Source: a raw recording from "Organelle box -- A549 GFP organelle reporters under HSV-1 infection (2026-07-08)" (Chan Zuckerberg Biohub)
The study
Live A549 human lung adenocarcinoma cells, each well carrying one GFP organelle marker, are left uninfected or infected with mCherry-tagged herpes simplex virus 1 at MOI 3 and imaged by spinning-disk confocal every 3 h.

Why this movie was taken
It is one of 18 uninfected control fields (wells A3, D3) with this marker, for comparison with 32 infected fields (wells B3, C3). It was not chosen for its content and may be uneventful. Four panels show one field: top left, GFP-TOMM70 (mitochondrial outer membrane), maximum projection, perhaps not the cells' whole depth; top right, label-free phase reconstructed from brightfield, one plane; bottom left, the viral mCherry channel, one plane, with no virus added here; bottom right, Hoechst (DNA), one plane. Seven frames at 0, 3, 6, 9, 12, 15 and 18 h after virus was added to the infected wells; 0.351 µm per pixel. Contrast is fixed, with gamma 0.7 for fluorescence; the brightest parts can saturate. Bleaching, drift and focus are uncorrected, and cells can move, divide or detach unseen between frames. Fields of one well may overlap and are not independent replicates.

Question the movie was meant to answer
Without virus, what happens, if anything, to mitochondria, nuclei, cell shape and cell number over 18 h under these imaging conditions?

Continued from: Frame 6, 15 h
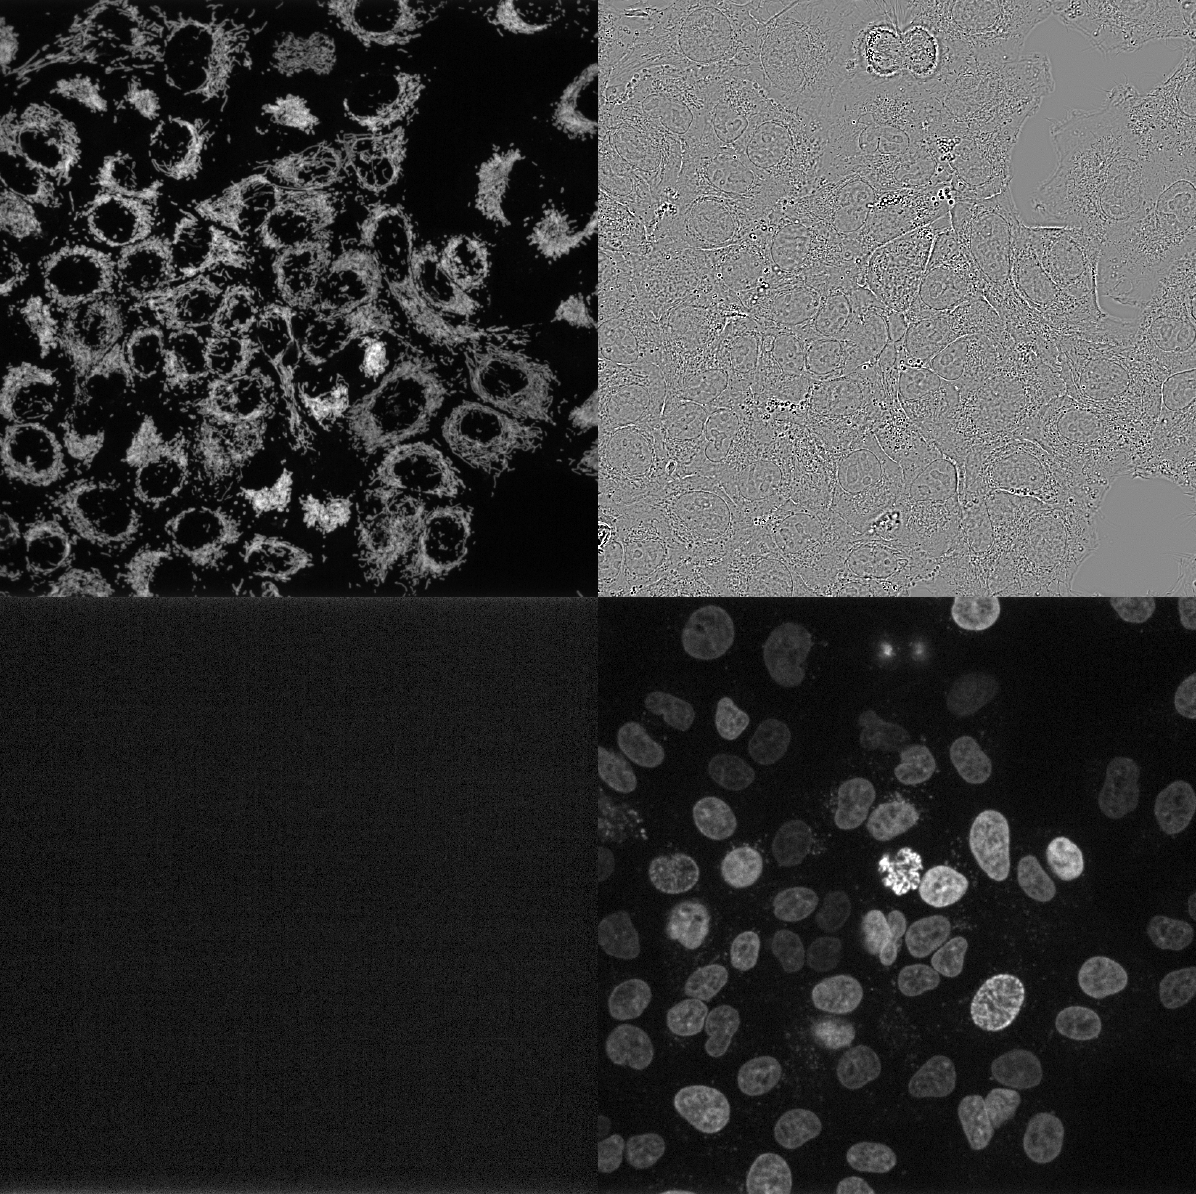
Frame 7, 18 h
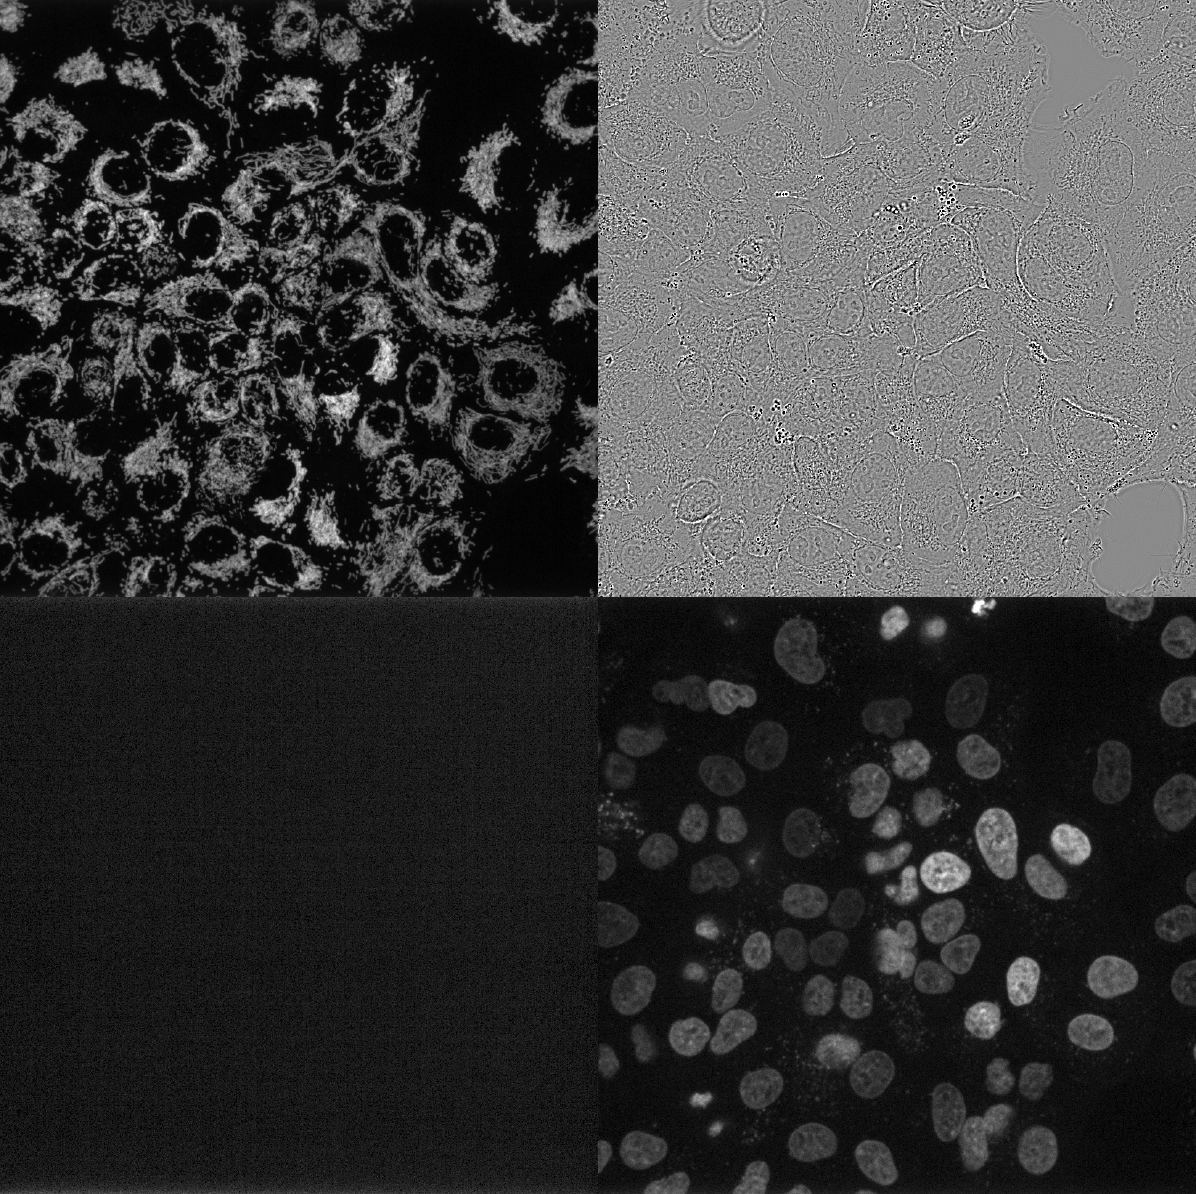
Division dominates the final interval, so the repeatedly imaged, uninfected sheet remains cycling at 18 h. The upper-margin telophase cell has completed mitosis, leaving two small nuclei, each ringed by mitochondria. The coarse nucleus near the lower gap has become two smooth nuclei in separate cells, supporting the prophase reading. The prometaphase cell has probably yielded the two small, irregular nuclei now in its place; a separate speck of chromatin beside one may be a micronucleus.

Several other interior nuclei have also become pairs. The mottled interior nucleus is replaced by two small blurred masses, each ringed by mitochondria, so that cell has probably divided too. Near the lower edge, a large nucleus is replaced by two condensed masses in adjoining rounded cells, fitting telophase; a cell at the upper border has condensed chromatin. Two further rounded cells have only faint, blurred Hoechst. The smooth one at the upper border, flat with a large nucleus at 15 h, is probably mitotic above the focal plane; the smaller, granular one could be mitotic or dying.

Cells have closed much of both gaps. Daughters and crowded cells often hold short mitochondria, while edge cells keep long filaments. One compact bright-TOMM70 patch has reopened into a crescent, so compaction is reversible. The far side shows only specks, and mCherry stays at background. Mild imaging stress cannot be excluded, but growth continues without general mitochondrial collapse.

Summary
Virus-free A549 cells form a cohesive, motile sheet that grows by division and crawls into bare substrate. At 0 h most cells carry threadlike, TOMM70-marked mitochondria around one interphase nucleus, while crowded cells gather theirs into caps. By 3 h networks rearrange as cells change shape, and a first interior division has almost certainly finished. At 6 h a margin cell rounds up with condensed chromatin and short mitochondria; by 9 h two flat cells with threadlike mitochondria occupy its place, so mitotic fragmentation is probably reversible. Divisions then recur: telophase at 9 h, cytokinesis and prometaphase at 15 h, and new small pairs plus probable telophase at 18 h. The sheet narrows its upper and lower gaps without fully closing them, and bare substrate falls from about 24% to about 3% of the field. Some daughters and crowded cells hold compact or short mitochondria, whereas well-spread edge cells keep long filaments. This fits mitochondria following cell shape and cell-cycle stage, although the movie cannot separate transport from fusion and fission.

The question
The movie answers it partly. Visible nuclei increase from about 57 at 0 h to about 80 at 18 h; division clearly contributes in every interval, but migration across the field border prevents an exact growth rate. Two other uninfected fields also gain nuclei (roughly 36 to 50 and 38 to 67), while one infected field does not. Cells round only transiently when mitosis can be followed. Mitochondria remodel without general collapse: visible pieces average about 3.5 µm through 12 h and about 3.2 µm at 18 h. This slight late shortening could reflect crowding, mitotic cells or mild light stress; one of the other control fields shortens and the other does not. Median nuclear Hoechst signal falls by about half, and nuclei dim in the other controls too, so bleaching or dye loss and dilution is likelier than nuclear damage. mCherry stays at background throughout. No death is confirmed, but unseen loss is possible.

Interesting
1. Mitochondrial compaction may follow division. The two brightest TOMM70 cells both divide between 6 and 9 h, and all four daughters form dense patches by 12 to 15 h, one later reopening. Less bright new pairs, at the upper margin from 9 h and the upper side at 18 h, compact too, so reporter overexpression is not needed to explain it; crowding or slow spreading of daughters is an alternative. Confidence is low to moderate. Compare compactness with time since division and GFP level across fields, and with untagged cells stained for mitochondria and membrane potential.

2. Two ragged chromatin masses diverge. The far-side one gives way abruptly to dim specks between 9 and 12 h, yet mitochondria there stay intact, so a nucleus leaving the single Hoechst plane fits at least as well as degradation. The other is a compact nucleus ringed by mitochondria from 9 h and is replaced at 18 h by two small masses with separate mitochondria, suggesting a living, dividing cell. Confidence is low to moderate. Track every 10 min in three dimensions with H2B and lamin reporters, plus a death dye.

3. Faint Hoechst puncta lie outside nuclei in every frame, partly near refractile granules, and also occur in other fields. Lysosomal dye, autofluorescence, extranuclear DNA or mycoplasma could explain them. The puncta are fairly clear, their identity is not. Use dye-free controls, LAMP1 staining, DNase and mycoplasma PCR.

